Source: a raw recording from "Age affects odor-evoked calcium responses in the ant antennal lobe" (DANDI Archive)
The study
The authors image calcium in the antennal lobe of living clonal raider ants (Ooceraea biroi) and ask whether odour coding differs between young, nurse-like ants (about two weeks old) and older, forager-like ants (about two months old). Ants received five general odorants or two alarm pheromones at 3% or 48%, or paraffin oil solvent.

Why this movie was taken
It is one trial of that collection, not chosen for what it shows. An 18-day-old clonal line B worker received 48% 4-methyl-3-heptanol (alarm pheromone), triggered from 2.4 to 7.4 s. GCaMP6s in Orco-positive olfactory sensory axons reports calcium in glomeruli. Two-photon, right antennal lobe; stated orientation up lateral, right anterior, though the picture may be rotated or mirrored. Top row: mean of 4 planes 25-70 µm deep; bottom: 4 planes 85-130 µm deep. Left: fluorescence, contrast set separately per row. Right: dF/F against the first 3 volumes (dark grey none, brighter a rise, black a fall). 40 volumes, 1.21 s apart, 0-47.18 s; 0.385 µm per pixel. Only 8 of 33 planes are used, so some glomeruli are missed. Planes are aligned in x and y only; depth shifts can cause flicker or mottling, and bleaching slow dimming.

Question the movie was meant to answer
Does calcium in the glomeruli change around the odour, and if so where, when and for how long?

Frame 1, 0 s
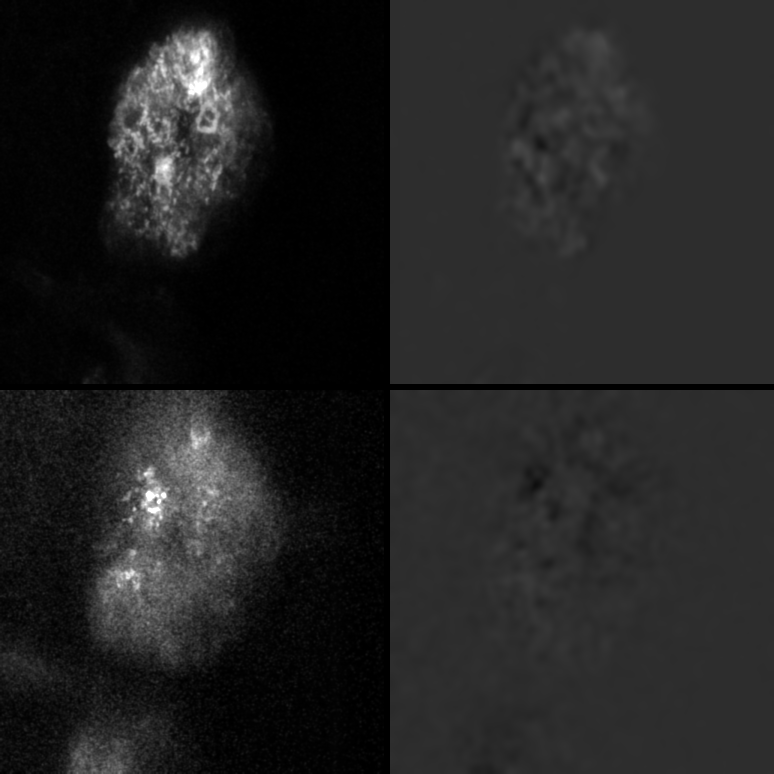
The antennal lobe is the ant's first odour-processing centre, and here it is at rest, about 2.4 s before the pheromone. In the antenna, each olfactory sensory neuron typically expresses one odorant receptor together with the co-receptor Orco, forming an odour-gated cation channel. Neurons sharing a receptor generally send their axons to the same glomerulus, where they synapse onto projection neurons and local interneurons. Clonal raider ants have roughly 500 glomeruli. Odour-driven spikes let calcium into the axon terminals, so GCaMP6s reports the sensory input to each glomerulus, while the unlabelled second-order neurons stay unseen.

In the shallow planes, the axons form a dense mosaic with several bright-rimmed, dark-centred rings, consistent with terminals concentrated at glomerular edges. Deeper, the lobe is hazier, probably from light scattering, with granular bright clusters that could be dense terminals or autofluorescence. Brightness here mixes reporter level, axon density and resting calcium, so a bright glomerulus is not necessarily active.

The dF/F shows only weak rises and falls intermingled, as expected from noise or slight movement within the baseline itself. No glomerulus stands out as responding. The trial will test whether 4-methyl-3-heptanol recruits a few glomeruli or many, and for how long.

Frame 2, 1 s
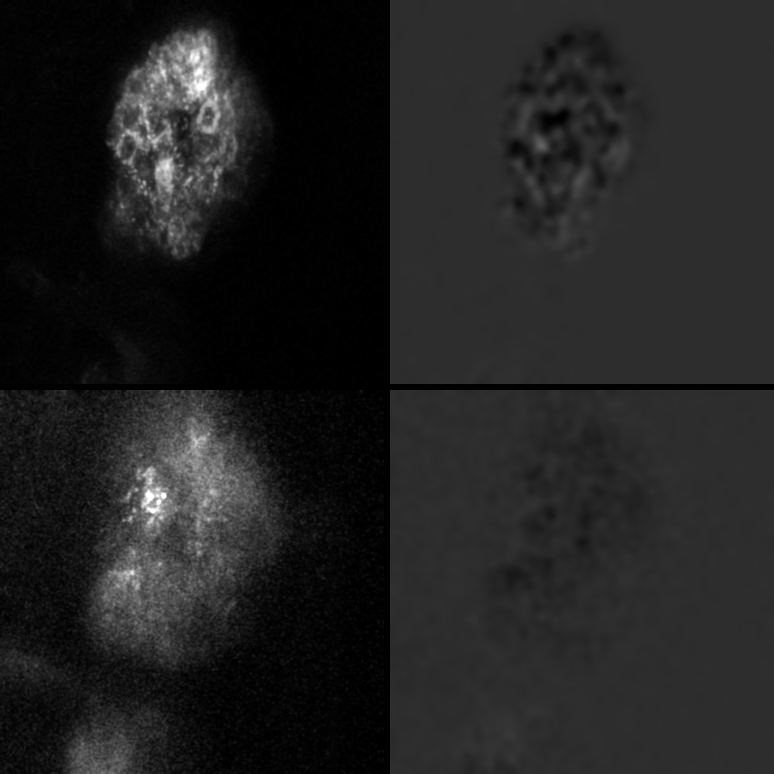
The antennal lobe has most likely shifted slightly in depth rather than changed its activity, since the pheromone is still more than a second away. In the shallow planes, the axon-rimmed glomeruli change outline: one ring becomes taller and more open, while the small rings at the opposite edge are redrawn as a connected mesh. That is what a slightly different optical slice through the same glomeruli would show. The dF/F agrees, with falls interlaced with thin rises along the rims, rather than one glomerulus brightening as a unit. In a living ant, haemolymph pumping or muscle contractions near the gut could move the brain this way.

Falling spontaneous firing could also lower resting calcium, but would not readily redraw glomerular borders. The deeper lobe dims only faintly and diffusely, perhaps because its blurred signal has fewer sharp edges to displace. This sets a practical bar: a convincing odour response should fill a glomerulus and outlast such flicker.

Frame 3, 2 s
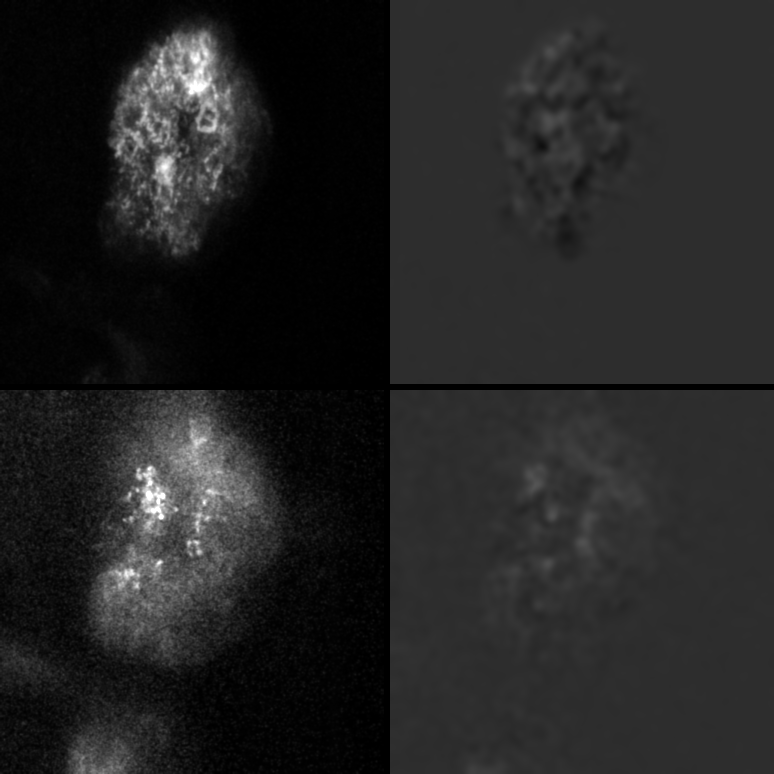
The antennal lobe still shows no clear pheromone response, and its glomeruli seem to be sliding back through the focal planes. In the shallow lobe, the open axon-rimmed ring becomes compact again and most of the falls weaken. Deeper, the granular clusters sharpen, and a chain of puncta ending in a tiny ring appears between the hazier regions. The faint dF/F rises follow these puncta rather than filling a glomerulus, so fine axonal or autofluorescent structures probably came into focus.

Odour delivery is triggered at about the time of this volume, so the first calcium entry cannot be excluded. However, the vapour must still reach the antenna and open receptor channels, spikes must travel to the terminals, and GCaMP6s takes a fraction of a second to brighten. This volume is also part of the baseline, so any very early response would be partly subtracted.

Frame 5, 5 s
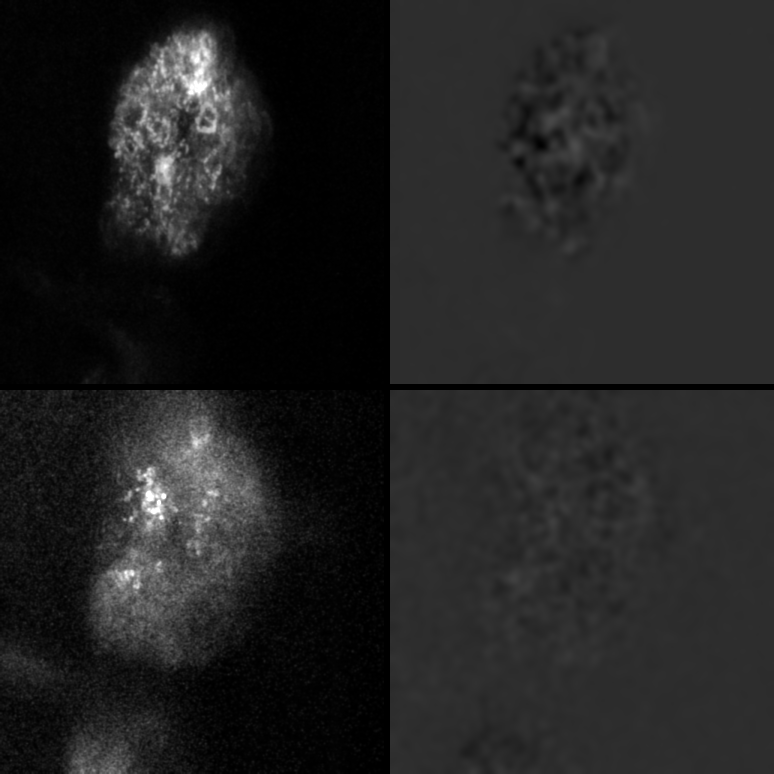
The pheromone valve has now been open for about 2.4 s, yet no glomerulus in these planes shows a convincing rise in sensory-axon calcium. In the shallow lobe, a weak rise near one margin at about 4 s has faded by 5 s, so it does not outlast the flicker. Falls deepen among the axon-rimmed glomeruli on the opposite side. Odour-suppressed firing or presynaptic inhibition could lower terminal calcium, but the strongest fall was already present at 2 s and the pattern remains a fine mottle, so displaced rims are likelier.

Deeper, the puncta and tiny ring stay sharp at 4 s, then blur by 5 s as their dF/F rises fade, supporting a focal shift rather than calcium entry.

Vapour may still be arriving, or responding axons may lie in the unshown planes. Earlier work in this ant found that alarm pheromones activate only a few glomeruli, so a response could easily be missed here.

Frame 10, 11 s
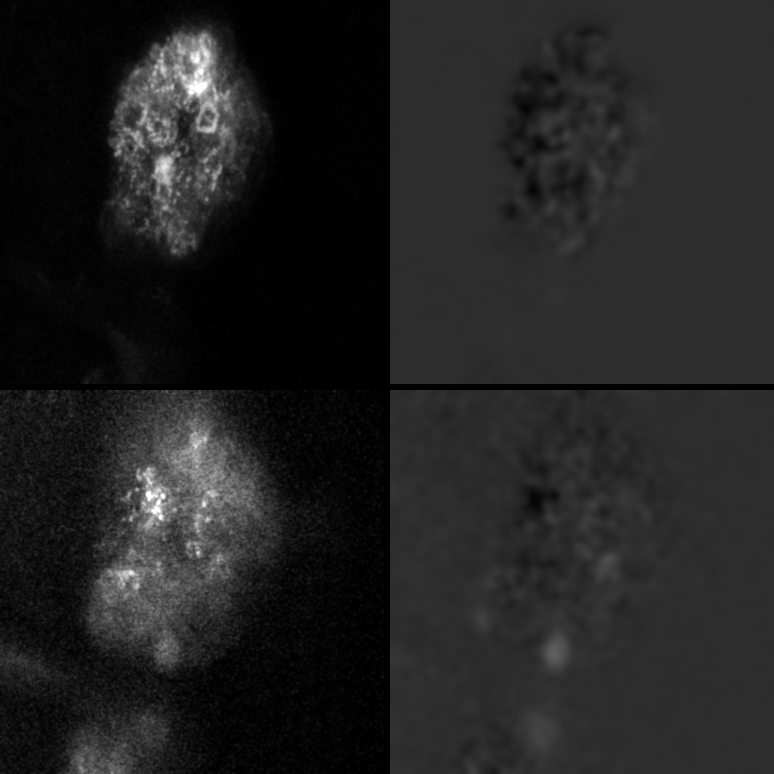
The antennal lobe now gives its first convincing response: in the deep planes, sensory axons in a compact, glomerulus-sized patch at one margin, roughly 10 µm across, fill with calcium. The rise is clear by 8 s, still present at 10 s and stronger at 11 s, when the patch's fluorescence has nearly doubled. Unlike the earlier mottle, it brightens as a unit and persists, so odour-driven firing is likelier than a focal shift.

The response appears about 6 s after the trigger, just after the valve closes. Receptor channels and GCaMP6s act much faster, so vapour transport probably explains most of the delay, with lingering pheromone perhaps sustaining firing.

A fainter rise starts alongside it in separate tissue beyond the lobe, possibly the opposite antennal lobe. Two weaker patches follow within the lobe: a second from 10 s, and a third, fainter still, at the opposite margin by 11 s. Falls deepen at the granular cluster and in the shallow lobe, where no glomerulus responds; movement or bleaching could explain these as readily as inhibition. So far, recruitment looks sparse.

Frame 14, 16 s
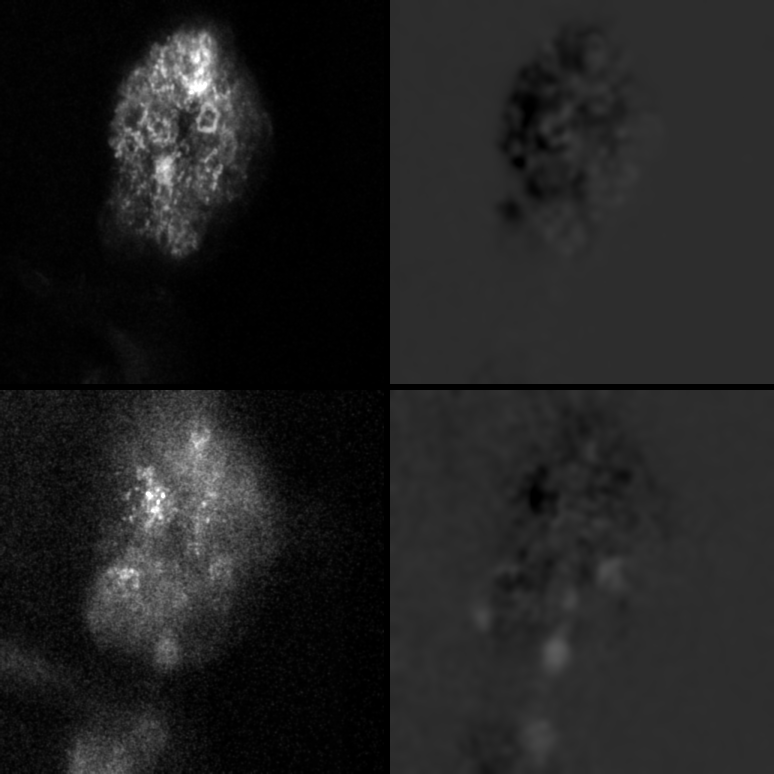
The pheromone-responsive sensory axons are holding their calcium up rather than recovering. The strongest glomerulus-sized patch, at the lobe's margin in the deep planes, stays near its 11 s level through 16 s, almost 9 s after the valve closed. GCaMP6s typically decays within a second or two of calcium clearing, so the sensor alone is unlikely to explain this plateau. Pheromone lingering around or inside the antennal sensilla probably keeps receptor channels open and axons firing, though slow calcium clearance could contribute. Slow receptor shut-off is another possibility: in fly larvae, some odorants leave a receptor tonically active after exposure (PMC4735300).

The second patch inside the lobe persists, fluctuating without a clear trend, and the third at the opposite margin also holds. These rises suggest a few glomeruli with graded input, although slow depth drift could still mimic the weaker ones. The rise beyond the lobe also continues, as expected if the other antenna drives its own lobe, while a diffuse fall develops beside it.

The shallow lobe still has no clear responder. Its falls deepen patchily, while the fall at the granular cluster changes shape between volumes, favouring movement over inhibition.

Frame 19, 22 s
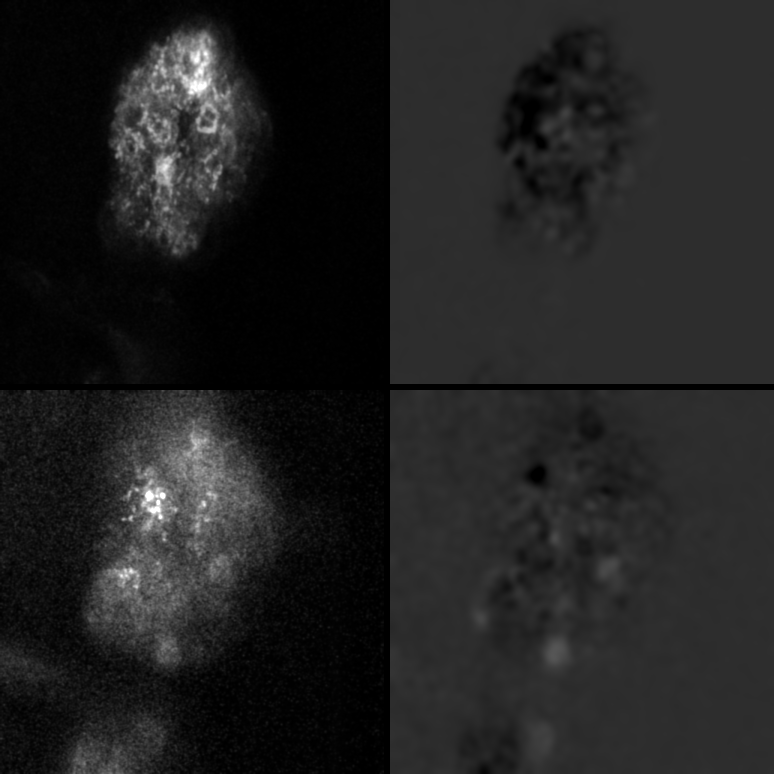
The pheromone-responsive sensory axons still carry raised calcium almost 15 s after the valve closed, but the strongest drive may be starting to ease. The strongest glomerulus-sized patch, at the lobe's margin in the deep planes, is slightly dimmer at 22 s than at 16-17 s, while the two weaker patches and the rise beyond the lobe show no clear decline. A small drop confined mainly to the strongest patch could reflect receptor adaptation or pheromone gradually leaving the antenna; bleaching could contribute, but should dim the other patches too.

No new glomerulus joins, so the extra time has not broadened recruitment in these planes. The three patches keep their positions while the mottle around them is redrawn from volume to volume, which makes passing movement a poorer explanation for the weaker two.

Falls spread and deepen across the shallow lobe, consistent with bleaching plus accumulating displacement. At the granular cluster the fall shrinks to a compact spot along one edge while neighbouring granules stay bright, as expected if a bright structure moved out of focus. Local inhibition remains possible but unsupported.

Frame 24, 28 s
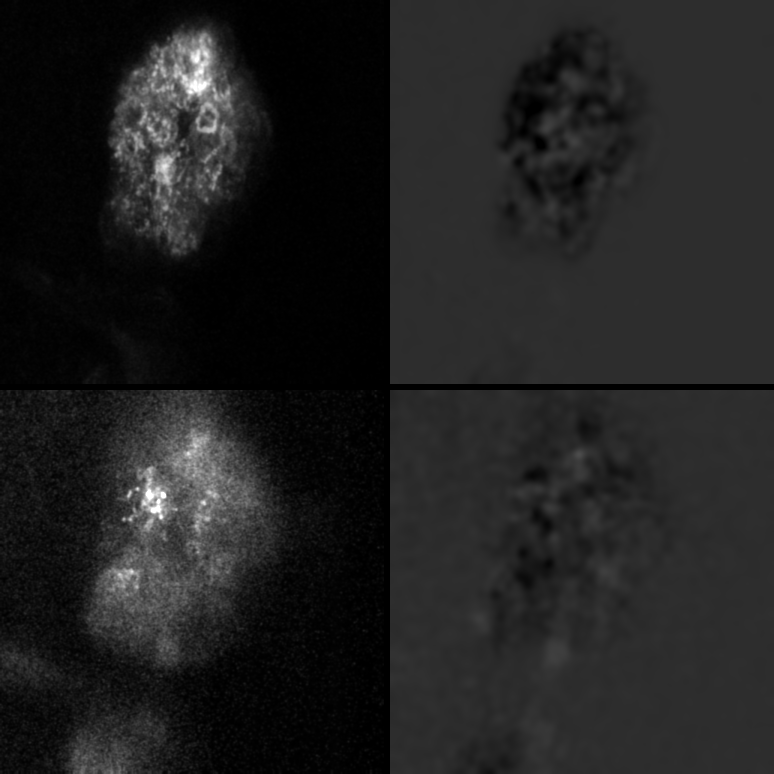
The pheromone-responsive sensory axons are now clearly losing their raised calcium, with the response falling away about 16-20 s after the valve closed. The strongest glomerulus-sized patch slips by 23-24 s, is near half its plateau by 25 s and little more than a third of it by 28 s. The rise beyond the lobe declines over the same interval. The second patch is noisier: it still stands out from its surroundings at 25 s, then drops at 27-28 s until it barely exceeds the mottle. The third declines least, keeping more than half its rise.

This overlapping decline suggests a common cause, probably falling pheromone at the antennae, with receptors closing, firing slowing and terminals clearing calcium. Differences between receptors in sensitivity or adaptation could stagger it. Bleaching alone should not produce such a quick drop confined largely to responding patches, although a depth shift might exaggerate it.

Thin rises near the granular and upper clusters, strongest at 27 s, follow bright fine structures and change between volumes, so they look like refocusing rather than newly recruited glomeruli. The shallow lobe still shows only falls.

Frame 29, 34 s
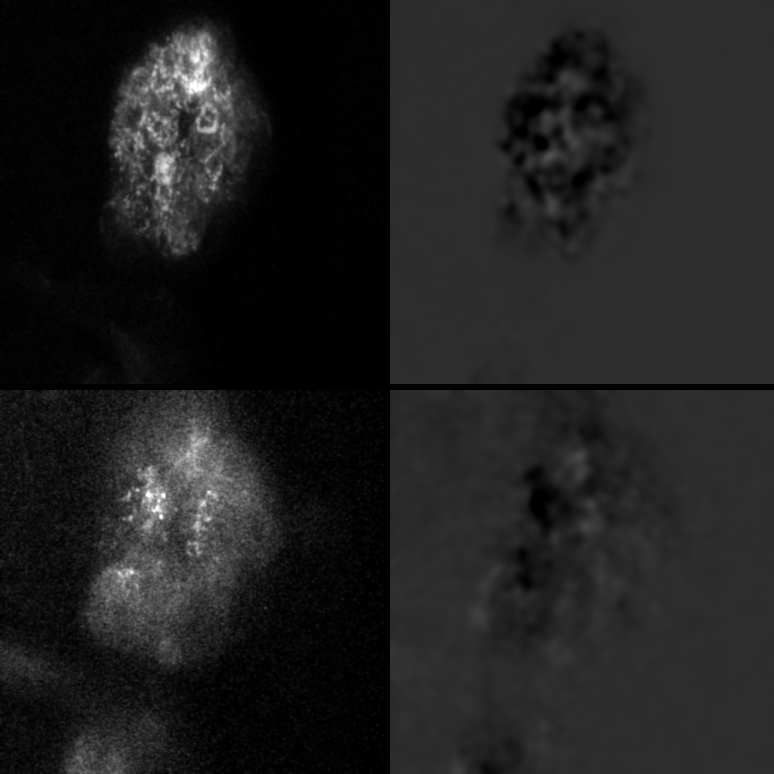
The pheromone response has almost ended: calcium in the strongest glomerulus-sized patch holds at a little over a third of its plateau until 30 s, drops by 31 s and is barely detectable at 34 s, about 27 s after the valve closed. The second patch, still faint at 29-30 s, is lost by 31 s, and the rise beyond the lobe fades over the same period. Sensory-axon firing has probably returned close to its resting rate as pheromone clears, letting the terminals remove calcium, with adaptation still possible.

The third patch, at the opposite margin, also drops at 31 s, but rebounds slightly at 34 s and merges with a thin edge of raised signal. It could be a weak responder that recovers slowly, but displacement of the lobe's edge now adds to its signal, so its end cannot be timed.

The granular cluster dims into a deepening compact fall while the neighbouring chain of puncta and tiny ring sharpens with matching dF/F rises. Such paired changes favour a depth shift over inhibition beside new activation. Shallow falls also sharpen around a ring-shaped glomerulus, still without a convincing response there.

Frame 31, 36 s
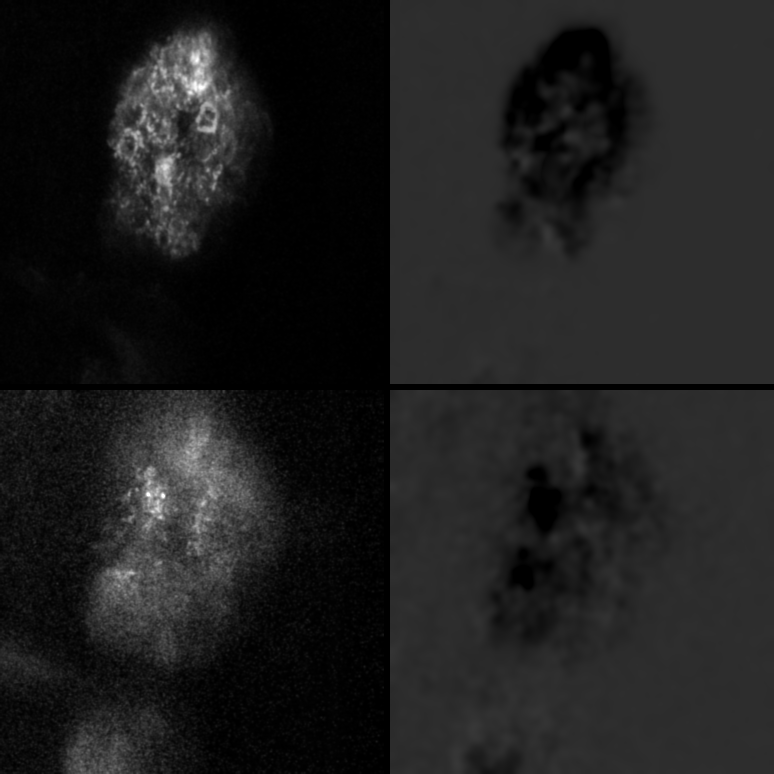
The antennal lobe probably moves in depth between 35 and 36 s, so this abrupt change says little about sensory-axon firing. The lobe barely differs from 34 to 35 s. Then, within one volume, two axon-rimmed glomeruli open into clear rings along one shallow margin, while a strong fall spreads over one end of the lobe and around its edges. Widespread loss of spontaneous firing could lower calcium together, but would not readily reveal new glomerular outlines. A muscle contraction or haemolymph pulse could.

The deep lobe agrees: the puncta and tiny ring blur and lose their rises, while falls deepen at both granular clusters. The third, weakest patch disappears in the same volume, but a shift this large would hide a small calcium signal, so its loss does not settle whether it was a responder.

The two stronger patches show no renewed rise. Their response appears over, although its final trace can no longer be separated from displacement. The tissue beyond the lobe still shows the diffuse fall that has built slowly since about 16 s; that gradual course suits bleaching or drift better than odour-evoked inhibition.

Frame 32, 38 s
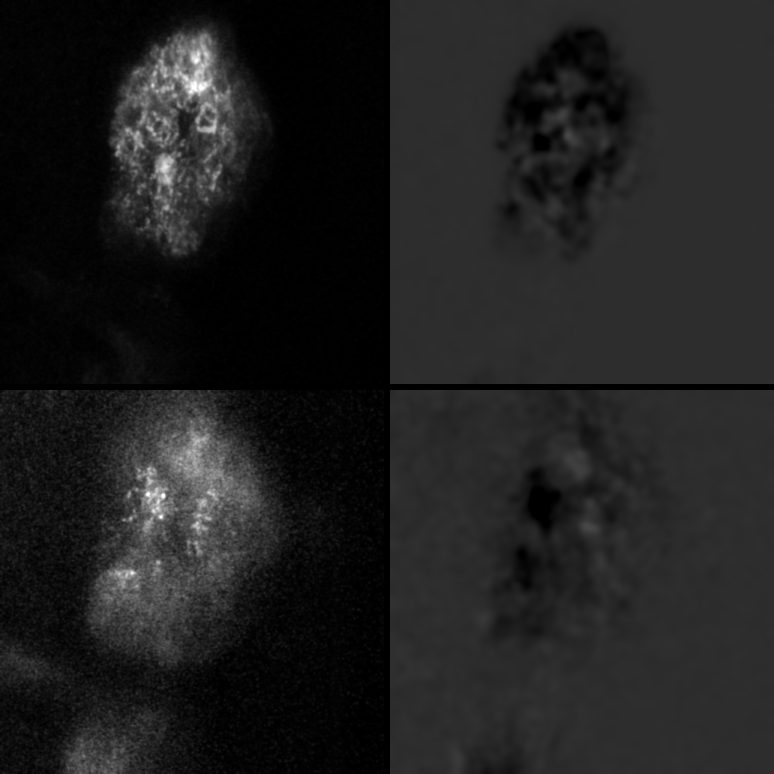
The antennal lobe appears to move partway back through the focal planes, so most of this change probably reflects displacement rather than altered sensory-axon firing. In the shallow lobe, the broad fall at one end breaks into patches within a single volume, and the ring at the margin loses its clear outline while a more central ring becomes easier to see. Bleaching would not reverse like this. Recovering calcium could brighten axons, but would not readily redraw glomerular borders.

In the deep lobe, the fine puncta sharpen and regain a small rise, while the fall at the lower granular cluster weakens. The fall at the other cluster persists, as does the one beyond the lobe, so the return is incomplete.

The rise near the upper cluster also recovers, now fainter and rounder. It lies where thinner rises were already present between about 25 and 35 s, before the 36 s shift dimmed them. It is roughly glomerulus-sized, but a signal that dims and returns with the lobe's movement is more likely refocused structure than a late calcium response.

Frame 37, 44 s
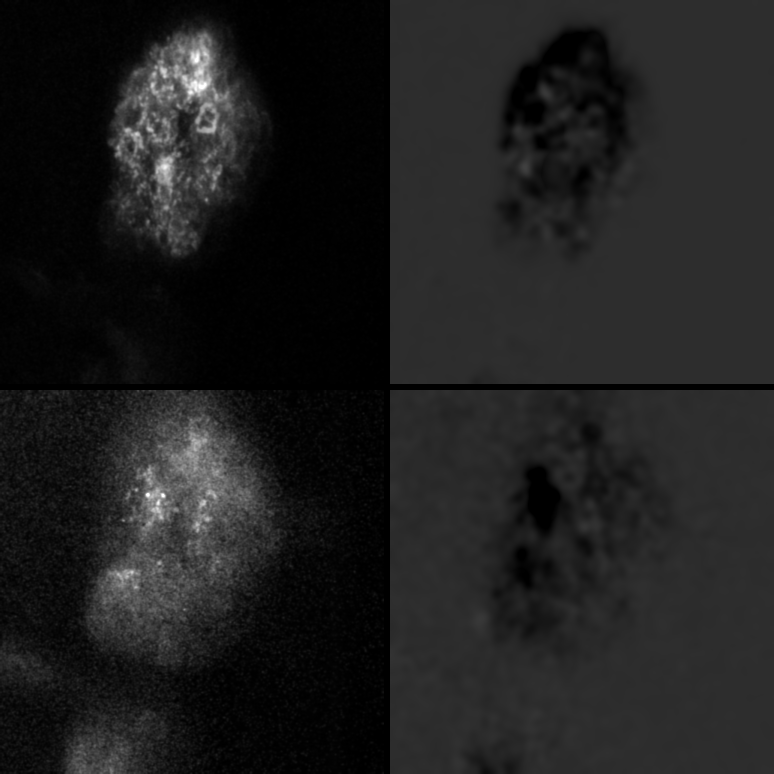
The antennal lobe shows no renewed pheromone response; it stays fairly steady until 42 s, then probably shifts in depth again by 44 s. In that last volume the shallow falls merge across one end and along a margin, much as at 36 s, while axon-rimmed glomeruli there open into darker-centred rings. A fall that returns together with the same kind of redrawn outlines fits recurring body movement, such as muscle contraction or a haemolymph pulse, better than repeated inhibition of sensory axons.

The rounded rise near the upper deep cluster weakens from 39 s and is essentially gone by 44 s. It fades partly before the shift, so a small calcium signal cannot be excluded, but it never strengthens into a response. The puncta keep their rise until 42 s, then lose it with the shift, as expected of fine structures leaving focus.

Deep falls persist and spread, probably through displacement plus bleaching. The site of the third patch, at the lobe's edge, regains a faint rise at 40-42 s, a little over half its earlier plateau, while the two stronger patches stay at or below baseline. Slow calcium clearance in a weakly driven glomerulus or a displaced lobe edge could each explain it.

